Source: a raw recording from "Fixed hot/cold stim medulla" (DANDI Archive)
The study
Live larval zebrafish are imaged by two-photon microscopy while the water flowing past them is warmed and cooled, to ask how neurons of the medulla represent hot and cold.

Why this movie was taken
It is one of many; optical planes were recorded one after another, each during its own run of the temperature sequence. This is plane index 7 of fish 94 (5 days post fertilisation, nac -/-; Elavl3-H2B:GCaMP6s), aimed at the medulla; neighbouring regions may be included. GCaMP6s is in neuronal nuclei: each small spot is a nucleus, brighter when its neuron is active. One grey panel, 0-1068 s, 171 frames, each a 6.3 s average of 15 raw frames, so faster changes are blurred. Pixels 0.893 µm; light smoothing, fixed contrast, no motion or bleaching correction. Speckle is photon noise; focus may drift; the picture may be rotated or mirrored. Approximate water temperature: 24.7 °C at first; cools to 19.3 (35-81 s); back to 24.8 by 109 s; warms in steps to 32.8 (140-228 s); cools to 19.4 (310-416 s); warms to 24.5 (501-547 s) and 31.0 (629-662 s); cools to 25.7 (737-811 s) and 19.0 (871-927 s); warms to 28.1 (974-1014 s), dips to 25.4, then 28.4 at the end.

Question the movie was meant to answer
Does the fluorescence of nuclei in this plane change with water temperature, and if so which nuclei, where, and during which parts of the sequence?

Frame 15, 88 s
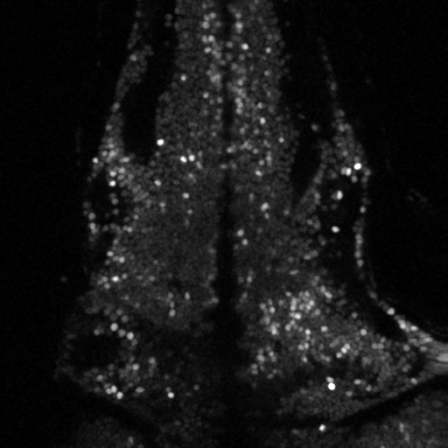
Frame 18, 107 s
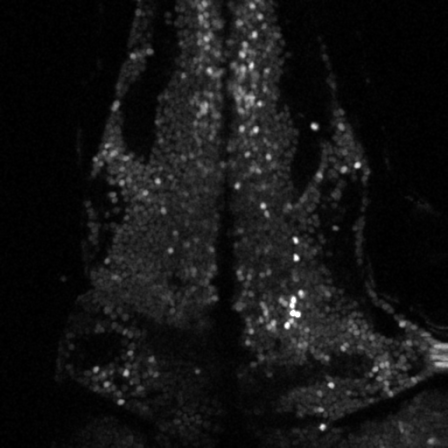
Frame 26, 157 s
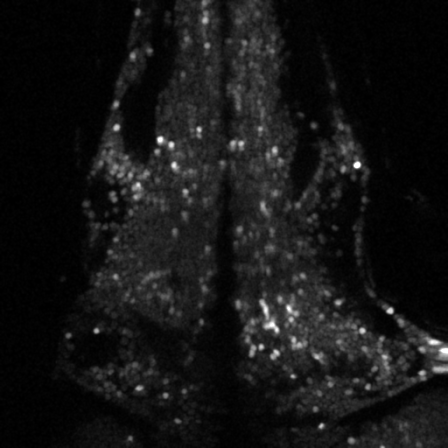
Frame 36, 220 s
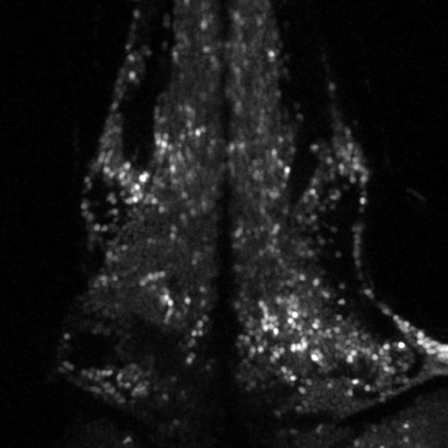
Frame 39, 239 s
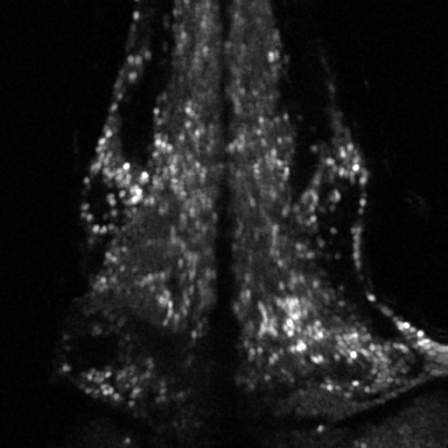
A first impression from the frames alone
Tonically bright column and most of the field fall nearly together at each warming from cold. Seen: the lateral column is bright through cold and neutral water, yet is nearly lost at 88 s, weak at 515-547 s and about halved from 974 to 986 s; it is bright again at 107, 559 and 1005 s. The broader field is also among its dimmest at 515-547 and 986 s. Between 974 and 986 s the plane barely changes. Inference: warming may actively inhibit a tonic population, with the recovery marking the end of that inhibition; withdrawal of cold drive cannot easily explain a column that is equally bright at 24-25 °C. Against this, the 515 s dip began before warming and two recoveries coincide with plane shifts.

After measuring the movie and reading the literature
Steadily active hindbrain neurons dim when water warms
In one larval zebrafish hindbrain plane, a few neurons (4 of 12 bright spots in a small column) that stay bright in both cold and neutral water dim each time warming starts from cold or neutral water, while nearby quiet cells keep their brightness.

Mammalian cold-sensing nerve endings fire steadily at comfortable temperatures, faster on cooling, and pause on warming. A few cells in this larval zebrafish hindbrain behave in a similar way.

Two tests speak against a broad claim and come first. The motif exceeds chance in only 1 of 5 other movies by a strict test, and no other plane shows this column. And focus is not excluded for every dip: at 1018-1030 s frames in the same plane are dim too.

What is seen: a Y-shaped column of bright nuclei. All 12 of its 12 spots dim at each of the three warmings from cold, and about 7-9 of 12 at the two warmings from neutral water; at two smaller warm-side steps only 2 and 4 do. The reader called the column tonic, but only 4 of 12 spots are bright in both cold and neutral water. A trace of three of these holds 0.83-0.93 of the display range in both, then falls to 0.61 at 88 s, 0.22 at 534 s and 0.32 at 993 s. Shifting the stimulus in time gives nothing comparable beyond a one-frame offset. Two features do not fit: a smaller fall at 31 s with no warming, and a slide that starts at 490 s, before warming.

Could the instrument have made it? Quiet granule cells keep their brightness within about 2.5% across the dips, so heat quenching is excluded. Temperature also moves tissue. Frames matched on three patches show the column bright for the 88 s dip (8, 8 and 10 of 10), with mixed results at 151, 528, 635 and 986 s. Averaging over 6.3 s blurs onset and cannot create a fall; clipping makes the falls look smaller.

'Most of the field' holds partly. At 88 and 986 s, 54% and 60% of spots dim within two frames, above all 114 non-warming pairs (maximum 45%). The slow 501 s warming does so only over a longer interval. Much of this is probably ordinary loss of cold responses.

The cause is untested. Active inhibition is possible, but the reader's argument for it fails, because tonic cold afferents that pause on warming would do the same. I put loss of drive at 0.5, inhibition 0.18, behavioural state 0.17 and focus 0.1. Recovery does not mark the end of warming: it comes at 94-101 and 999 s with the water still warming.

The nearest paper opened is PMC4591370, on peripheral endings in mouse. What is left as new is a central example in fish, in one plane of one animal. No source paper was found. Behaviour tracking, a static marker and transmitter block would separate the rivals.

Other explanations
1. Active inhibition by a warm-driven group (the reader), about 0.18. For: fast deep fall from a tonic level, also from neutral. Against: its key argument fails, because cold afferents are tonically active near neutral and are silenced by warming in mammals. No test here separates the two.
2. Behaviour, arousal or motor state, about 0.17. For: field-wide change at 88 and 986 s, the 31 s fall, the early slide at 490 s. Against: tight link to warming onset (rank 2 of 171). No behaviour data.
3. Temperature-driven focal shift, about 0.1 as main cause across events. For: nearer patches give few bright matches at 986-993 s (3 of 10) and none or one at 1024 s; planes shift near 140, 540-640 and 1000-1030 s. Against: 88 s is clean in all three patches (8, 8, 10 of 10), granule patch matches 8-9 of 10 at 986-993 s. It may well make the 1018 s fall and help the 553 and 1005 s recoveries.
4. Heat quenching of GCaMP, bleaching, clipping: below 0.02. Granule patch flat; clipping hides falls.
5. Plain loss of a static cold response: likely for most of the field and for the cold-only column spots, not for the 4 tonic spots.

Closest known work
Nearest: PMC4591370 (passages opened). Cold-sensitive endings of mouse cornea fire at rest, more on cooling, and fall silent for seconds on rewarming before basal firing returns. Same: tonic level, pause on warming, return. Differs: periphery, mouse, model and nerve recording.
PMC7272120 (passages opened): mouse forepaw C-fibres with ongoing cool-driven firing are silenced by warming. Differs: periphery, mouse.
PMC4843090 (passages opened): insect cold receptors excited by cooling, inhibited by warming.
PMC12151342 (opened in part): zebrafish mixed thermosensory and motor neurons; the parts read describe no such group.
From memory, not opened: heat ON and OFF types in larval zebrafish hindbrain (Haesemeyer and colleagues).
Left as new: a central, fish example in a few hindbrain cells, in one plane.

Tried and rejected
Heat quenching: rejected by flat granule patch. Focal drift: rejected for 88 s, weakened for 151, 528, 635 and 986 s, not rejected for 1018-1030 s. The first plane match used one granule patch and looked cleaner than the three-patch repeat; some of its matches were dim too: frame 25 matched frames 87 (0.32) and 103 (0.57), frame 86 matched 104 (0.57), frame 102 matched 87 (0.32). Random dips: time-shift null. 'Dip before warming at 515 s': warming is listed from 501 s, but the slide from 490 s is real. 'Recovery marks the end of warming': fails at 94-101 and 999 s. My first field control used four pairs only (7-27%); 114 pairs widened it to a maximum of 45%. First registration script failed; a check output was cut, so its parts 2 and 3 were rerun in a check.
PROCESSING: 6.3 s averaging cannot create a fall but blurs onset and hides bouts of movement; fixed contrast clips the tonic level; temperatures are approximate to several seconds.

